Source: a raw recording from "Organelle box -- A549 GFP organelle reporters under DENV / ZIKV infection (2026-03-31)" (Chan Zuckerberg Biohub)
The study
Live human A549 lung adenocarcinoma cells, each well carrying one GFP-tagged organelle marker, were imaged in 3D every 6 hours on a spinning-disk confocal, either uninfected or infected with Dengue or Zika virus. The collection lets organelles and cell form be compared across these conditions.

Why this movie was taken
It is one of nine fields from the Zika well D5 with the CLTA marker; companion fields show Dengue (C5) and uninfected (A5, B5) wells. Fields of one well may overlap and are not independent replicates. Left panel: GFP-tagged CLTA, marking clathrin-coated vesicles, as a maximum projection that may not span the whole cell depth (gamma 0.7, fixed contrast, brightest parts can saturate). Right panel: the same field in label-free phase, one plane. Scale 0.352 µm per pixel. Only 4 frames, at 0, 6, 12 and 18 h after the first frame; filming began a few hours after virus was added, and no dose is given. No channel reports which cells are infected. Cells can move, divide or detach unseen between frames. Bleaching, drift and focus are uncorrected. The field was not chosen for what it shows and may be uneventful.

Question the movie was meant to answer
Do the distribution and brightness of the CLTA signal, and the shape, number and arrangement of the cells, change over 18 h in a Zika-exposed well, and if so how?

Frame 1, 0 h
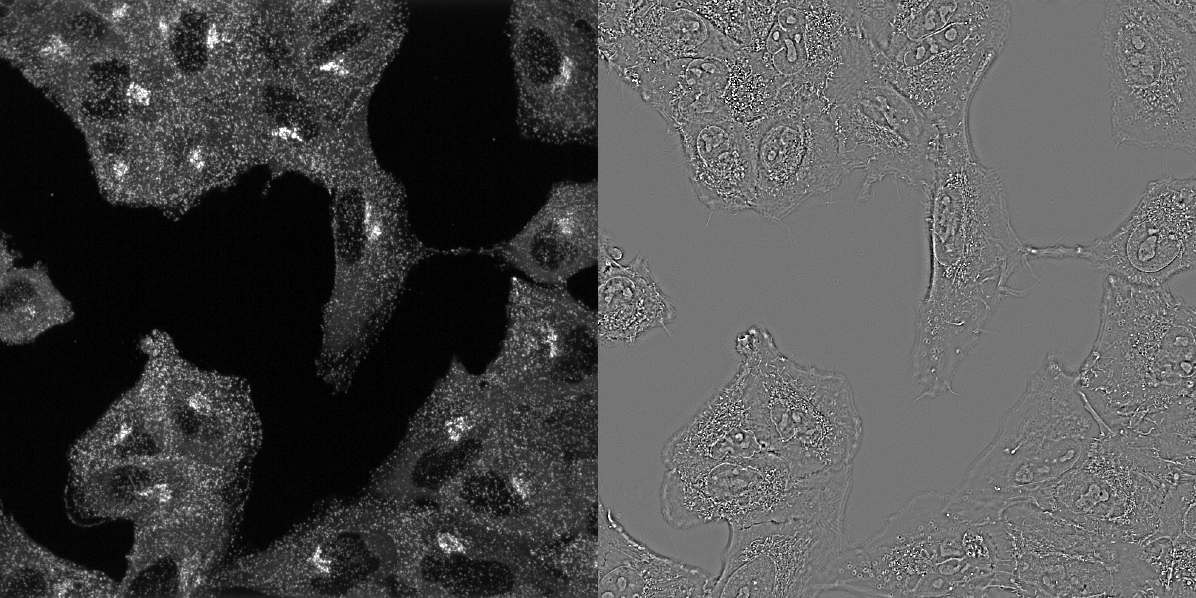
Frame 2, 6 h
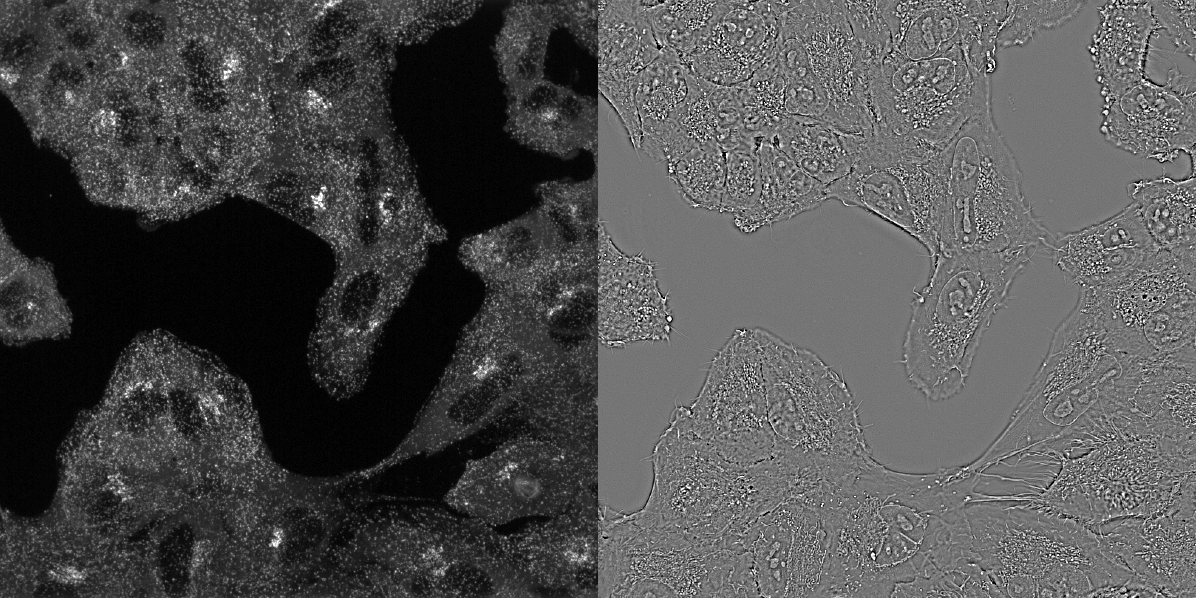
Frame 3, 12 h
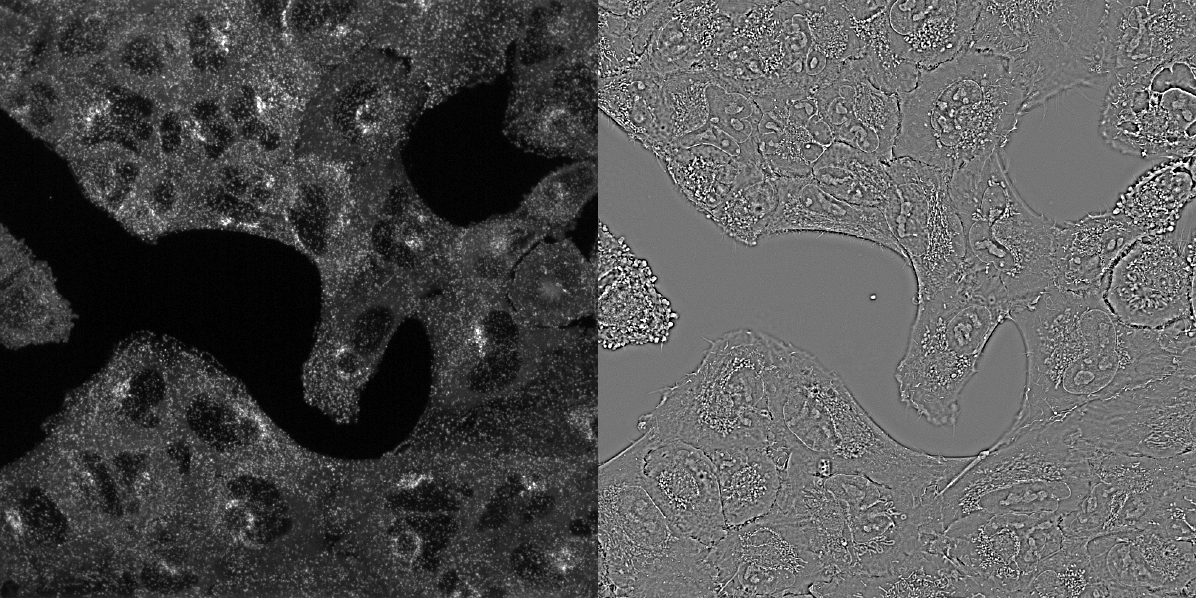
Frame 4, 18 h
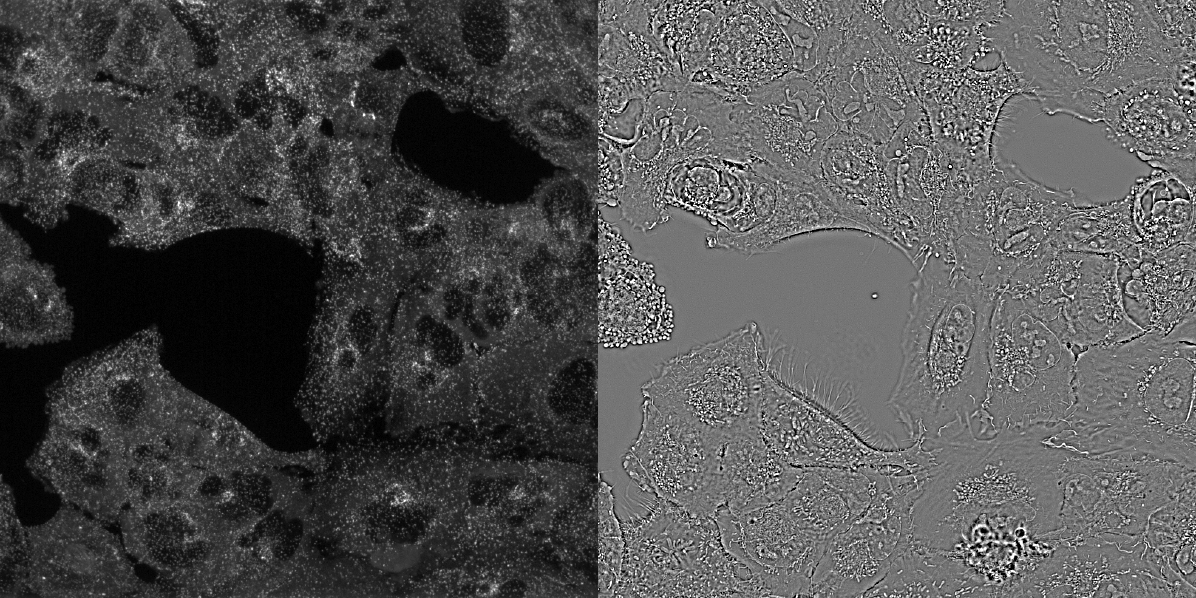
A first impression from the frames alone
The juxtanuclear clathrin compartment reshapes into a persistent ring around a round, CLTA-poor body. Seen: the tongue cell's CLTA cluster is a loose band beside the nucleus at 6 h, encircles a round CLTA-poor area (about 6-8 µm by the earlier note) at 12 h, and a similar hole with a punctate rim is still there at 18 h after the cell has spread. Other cells show comparable rings. Persistence over two frames argues against a chance projection of scattered puncta. Established: Zika gathers ER into juxtanuclear, often ring-shaped factories that indent the nucleus and sit close to the Golgi. Inference: the ring may be TGN/endosomal coats displaced around such a factory. A vacuole, a micronucleus or nuclear lobe, or ordinary Golgi curvature would look alike. No channel marks virus.

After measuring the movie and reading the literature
Clathrin rings beside nuclei in a Zika well
In two fields of one Zika-exposed well, the clathrin beside the nucleus formed clear rings around round bodies in 13 of 64 inspected spots, against 0 of 96 in three uninfected fields, which fits, but does not prove, the known virus-made compartment beside the nucleus.

No virus, ER, DNA, TGN or lysosome marker is available, so what lies inside these rings could not be tested. What can be tested is whether they exist and where.

They exist. In the tongue cell the juxtanuclear clathrin is a loose crescent at 6 h and a rim 8-9 µm across at 12 and 18 h. None of 200 shuffles of the same puncta matched the ring at either time, while at 6 h 192 of 200 did. Phase shows a round area without nuclear outline or nucleolus. This is the only cell followed through the change, and its identity between frames is inferred; two other 12 h rings were not found at 18 h. Rings in two further cells sit in nuclear indentations.

They follow exposure. In two randomised sets, strict rings were called in 13 of 64 Zika crops, 4 of 32 Dengue crops and 0 of 96 uninfected crops. Blinding was partial, since I had seen several sites before. Loose ring calls occurred in uninfected cells too (5). Each virus has one well, so a well effect remains possible.

Several measurements weaken the viral reading. Strict calls do not clearly rise with time (4 of 18 exposed crops early, 8 of 30 late). With a fixed brightness scale the late excess remains for Zika, partly because uninfected fields fall, and Dengue nearly overlaps controls. The second set gave no Dengue ring in 16 crops. The smoother phase interior is a modest shift with overlap.

Imaging could matter. The maximum projection may omit depth, and projected puncta can mimic a rim, though shuffles do not produce one. A complete shell around a sphere would fill the hole in a full projection, so the structure is either an open ring or cut off in depth; the z-stack is needed. No averaging is involved, and the size reduction is too slight to make an 8 µm ring.

The best explanation, about 0.7, is a replication compartment with TGN/endosomal coats around it. The nearest opened paper, PMC8699624, shows such Zika compartments beside bean-shaped nuclei with GM130 Golgi around or at the core; PMC13288479 shows clustered replication vesicles in A549 cells. An aggresome-like body is the closest rival and may be the same object. What is left as new is the clathrin rim and its formation in a live cell, not found in print. NS3 or dsRNA with TGN46 staining, z-stacks, SEC61B wells and blind per-cell scoring of all fields would decide it.

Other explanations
1) Aggresome or stress inclusion at the MTOC. About 0.12. For: same place and shape, and Zika induces aggresomes in A549. Against: barely separable, since that paper places replication vesicles within it. Needs dsRNA/NS3 and vimentin; cannot be run.
2) Ordinary Golgi/TGN curvature or cell-cycle state. About 0.09. For: 5 loose ring calls in uninfected crops; strict calls already at 0-6 h. Against: 0 of 96 strict calls in uninfected crops.
3) Large vacuole or lysosome. About 0.05. For: round and CLTA-poor. Against: grainy phase interior rather than a clear lens. Needs LAMP1.
4) Micronucleus or nuclear lobe. About 0.03 for the tongue cell. For: (425,375) looks like one. Against: no outline or nucleolus in the tongue ring. Needs DNA stain.
5) Chance or display artefact. About 0.01: 0 of 200 shuffles at 12 and 18 h, low saturation.
A well difference unrelated to virus cannot be excluded with one well per virus.

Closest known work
PMC8699624 (opened in passages), nearest: the same juxtanuclear round or toroidal ZIKV and DENV compartment, bean-shaped nucleus, rise between 12 and 24 h; the caption of the GM130 panel (g, g') says Golgi lies at the core and surrounding the viroplasm, so it probably shows the equivalent. Differs: SNB19 cells, fixed GM130 (cis-Golgi) staining, no clathrin match in passages searched. Left as new: the clathrin compartment as the rim, followed in a live cell.
PMC13517270 (opened in passages): ZIKV compartment toroidal 96% of the time, Golgi on its surface and/or core; NS3 alone makes a similar body. Differs: SNB-19, immunostaining, no clathrin match.
PMC13288479 (opened in passages): A549, ZIKV/WNV replication vesicles cluster at the MTOC in a vimentin cage. Same cell line; no Golgi or clathrin match.
PMC8648732 (opened in passages): DENV/ZIKV expand Golgi (GM130); no ring or clathrin match.
PMC8435300 (abstract opening only): ZIKV factories, Golgi barely visible by EM in glioblastoma cells.
Searches for clathrin or TGN around flavivirus factories gave no direct report.

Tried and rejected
Gallery of the ten brightest CLTA clusters per field: selection favours compact clusters, so not used for rates; its three clear rings were all in Zika fields. Low detector thresholds (>0.25) score random puncta. The first chance test used a coarse grid and was replaced by the full detector. Fixed brightness scaling weakens the Dengue contrast and the time trend. Looking back at four late-ring sites gave no second band-to-ring sequence and no lasting ring. Crop-level Fisher p=0.0002 is not offered as evidence for infection, because crops from one well are not independent. The claim in my first draft that clear rings are few at first and many late was dropped: strict calls do not show it.

